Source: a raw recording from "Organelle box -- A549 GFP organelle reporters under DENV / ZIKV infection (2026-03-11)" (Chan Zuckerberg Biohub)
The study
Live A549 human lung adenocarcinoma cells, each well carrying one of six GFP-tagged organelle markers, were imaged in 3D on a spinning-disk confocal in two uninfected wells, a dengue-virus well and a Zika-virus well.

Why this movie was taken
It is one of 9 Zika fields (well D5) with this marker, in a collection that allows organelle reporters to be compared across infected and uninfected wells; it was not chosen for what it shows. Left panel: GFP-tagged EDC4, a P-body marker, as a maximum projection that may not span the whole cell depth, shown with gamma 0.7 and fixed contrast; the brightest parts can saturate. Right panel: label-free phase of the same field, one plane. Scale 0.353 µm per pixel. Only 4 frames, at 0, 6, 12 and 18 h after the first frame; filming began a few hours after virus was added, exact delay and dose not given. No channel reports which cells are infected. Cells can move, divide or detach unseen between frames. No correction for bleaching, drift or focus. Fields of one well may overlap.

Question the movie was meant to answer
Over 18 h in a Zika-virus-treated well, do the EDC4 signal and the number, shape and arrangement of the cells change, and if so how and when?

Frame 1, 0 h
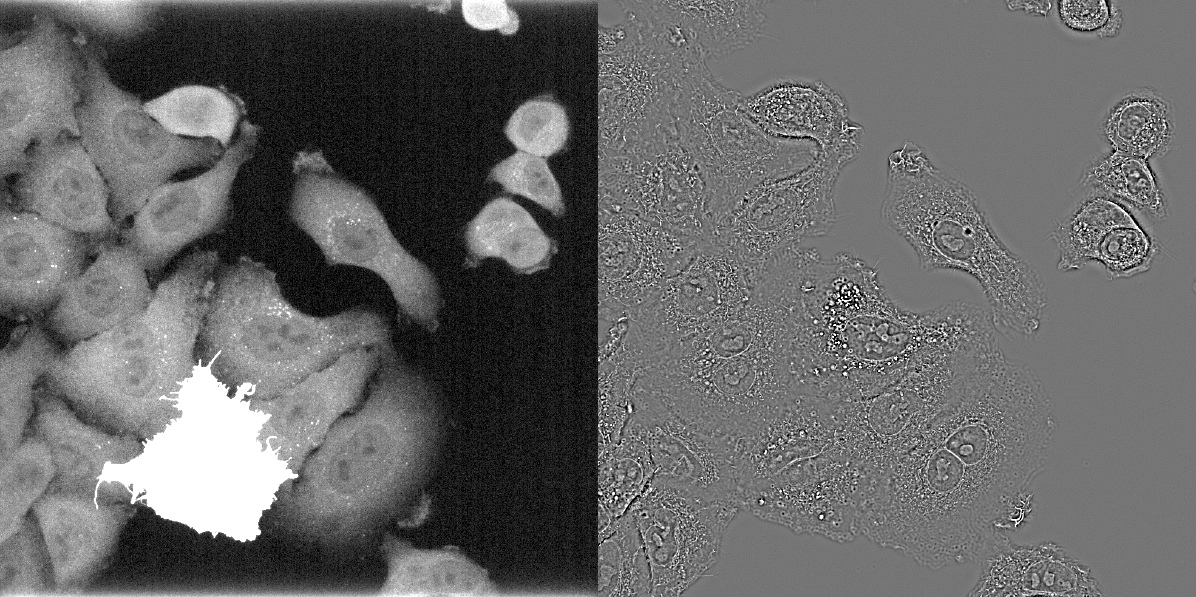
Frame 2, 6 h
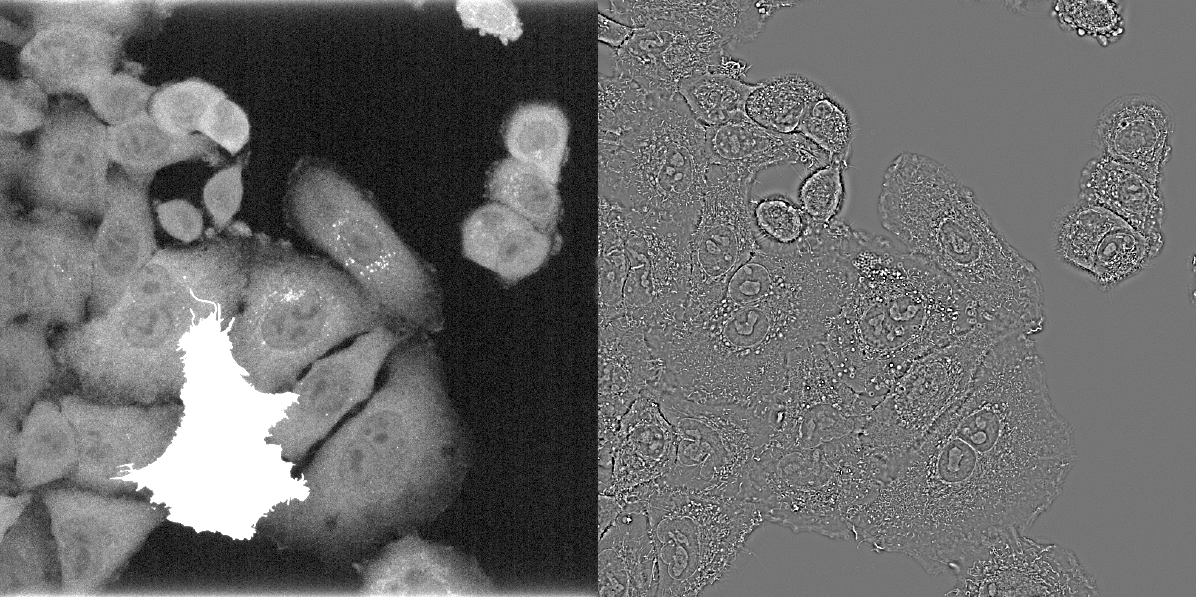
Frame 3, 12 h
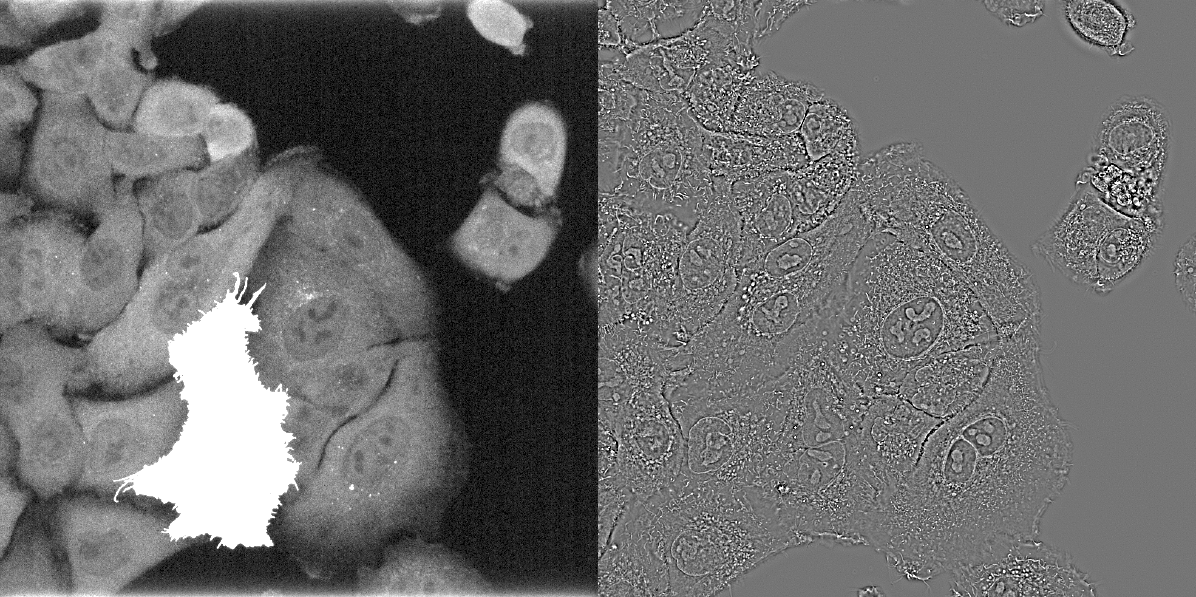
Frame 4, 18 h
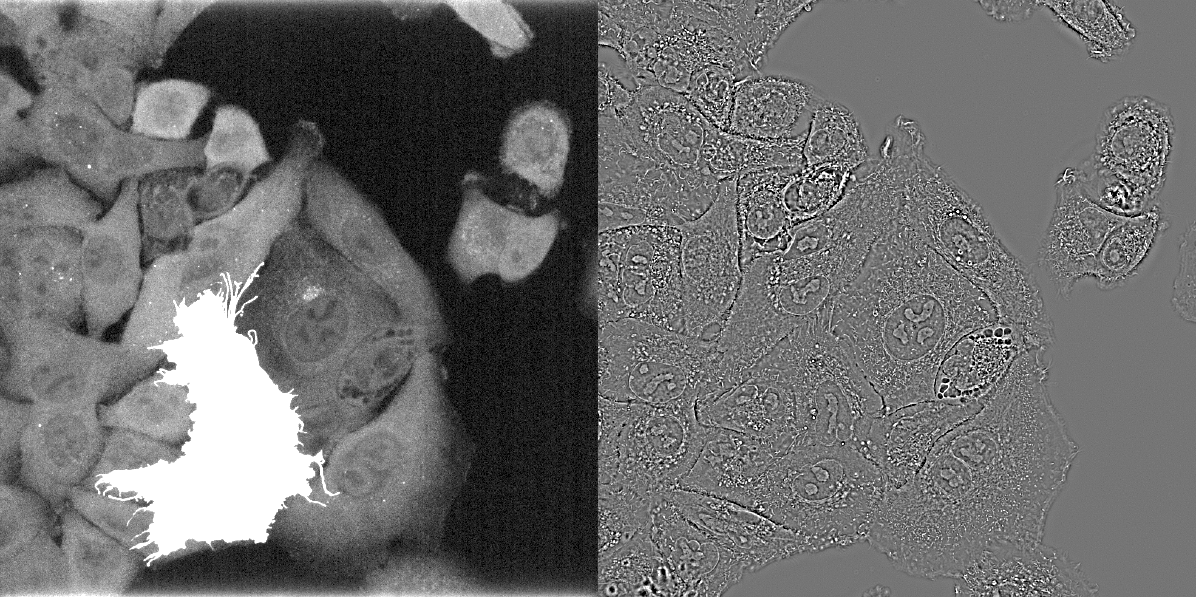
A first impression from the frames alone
Round EDC4-excluding vacuoles fill one small cell within six hours while its neighbours stay flat. At 12 h this cell is spread and shows no obvious vacuoles. At 18 h it is packed with round compartments that exclude EDC4 and have sharp phase outlines, many lined up along its margin, while touching cells keep intact nuclei. Known work describes ER-derived vacuolation in Zika-infected cells, so this is the field's best candidate for a viral effect. The notes report similar cells at 18 h in two other Zika fields and none in three uninfected fields. The peripheral position also leaves macropinosomes or swollen endolysosomes open, because ER vacuoles more often begin round the nucleus. Infection and vacuole origin are inferences.

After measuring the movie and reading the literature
Clear bubbles fill scattered virus-treated cells by 18 h
In a Zika-virus-treated culture, one small lung cell that looked ordinary at 12 h is lined with round, clear compartments at 18 h; about five other cells with larger clear spaces were seen by eye in two more Zika fields and one dengue field, and none in two uninfected fields, but whether virus caused them was not tested.

What is missing comes first: no channel reports infection or the vacuole membrane, so neither viral cause nor ER origin could be tested, and my detectors could not replace a blind count.

What is seen is clear in one cell. It lies between two large flat cells near the free edge. At 12 h it is spread and granular. At 18 h it has contracted and carries dark, bright-rimmed compartments along its margin and at both poles, while its large neighbours keep intact nuclei. The spots have a median diameter of 1.7 µm and most are dimmer than cytoplasm in the EDC4 channel, though not as dark as background. Spots dark in both channels cluster here at 198 px, against at most 87 px in the other 23 frames, with thresholds chosen after seeing this cell. Maximum projection can hide a vacuole but not invent a round hole that phase also shows. The single phase plane could have missed earlier vacuoles, so the onset is bounded only loosely, and that it is the same cell is inferred from position.

By unblinded eye, about 6 cells in 4 of 4 virus-treated fields are vacuolated at 18 h, and none in 2 uninfected fields. In Zika fields 6 and 7, and at the edge of the dengue field, the spaces are larger and irregular and surround a core of nucleus and organelles. The small-round marginal pattern is seen in the index cell alone. The density measure goes against a general claim: the other virus fields at 18 h (76, 49, 41 px) overlap the uninfected ones (14, 60 px), because it does not register large spaces. With one well per virus, well and virus cannot be separated. The dengue cell, although single, argues against an effect peculiar to Zika.

Vacuolation of infected cells remains the best explanation, at about 60%. A review I opened describes ER-derived vacuoles and paraptosis-like death in Zika infection, and a myoblast study reports strong vacuolation at 48 h; the original report could not be opened. Crescents near the nucleus in other cells fit swollen ER. Small marginal vacuoles in the index cell fit macropinosomes or endolysosomes as well. Stress of a crowded cell without infection, or fluid trapped between cells, is not excluded.

The dataset has no paper and its record does not mention vacuoles. The kind of change is known; what is added is a handful of live examples in A549 cells. Blind counts in all fields, the LAMP1 reporter wells of this collection, viral antigen, an ER label and a dextran pulse would decide.

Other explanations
1. Virus-associated, but macropinosomes or swollen endolysosomes (about 27%, the rest of the 60%). For: round, marginal, 1.5-2.7 µm; drug-treated A549 cells can form macropinosome-derived vacuoles (abstract only). Against: no ruffle on the index cell; crescents near the nucleus in other cells. Undecided without a marker.
2. Stress or death of a crowded or post-mitotic cell, unrelated to virus (about 25%). For: small contracting cell, rare event, only two control fields opened, one well per virus. Against: none in 8 uninfected frames by eye.
3. Extracellular pockets trapped between a contracting cell and its neighbours, or cell-in-cell engulfment (about 12%). For: marginal position; a real GFP-dark gap beside the index cell; body-within-a-cell look in ZIKV_6 and ZIKV_7. Against: in the index cell the spots are separate, round and inside a continuous outline; the ZIKV_6 cell shows one nucleus before and after.
4. Projection, focus or display artefact (about 3%). Against: two independent channels agree and the large neighbour's nucleus stays sharp.

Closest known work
Nearest opened: PMC6971992 (passages), a review describing time-lapse and electron microscopy of ER-derived vacuoles in Zika-infected cells, leading to paraptosis-like death and blocked by PI3K/Akt inhibition. Same: clear vacuoles in Zika culture. Differs: infection and ER origin were established there; A549 was not in the passages returned.
PMC7508361 (opened, passages): Zika-infected human myoblasts show strong vacuolation at 48 h, read as paraptosis; other cell type, later, electron microscopy.
Monel et al. 2017 EMBO J, PMC5470047, the original report: tried, not in the open collection; known only through those two papers.
PMC9555206 and PMC7697661 (abstracts only): vacuoles in Zika-infected neural progenitors.
PMC9431523 (opened, word search): Zika cytopathic effect in A549 by impedance; no match for vacuoles or paraptosis.
PMC9640912 (opened, word search): live ER imaging in dengue infection; no match for vacuoles, dilation or swelling.
PMC9267113 (abstract only): drug-induced macropinosome-derived vacuolation in A549.
Left as new: live label-free examples in A549 (about 5 cells in Zika fields, 1 in a dengue field), without proof of cause.

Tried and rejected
A closed-rim detector requiring strong GFP exclusion missed obvious cases. Whole-field counts of dual-dark spots rose with time in virus fields but also in the shifted control, and were discarded. One run returned no output. The local-density measure singles out the index cell but not the other vacuolated cells. A Zika-only effect was rejected because one cell in the dengue field has comparable large vacuoles. Granular cells with beads seen from 0 h, also in uninfected fields, were not counted.

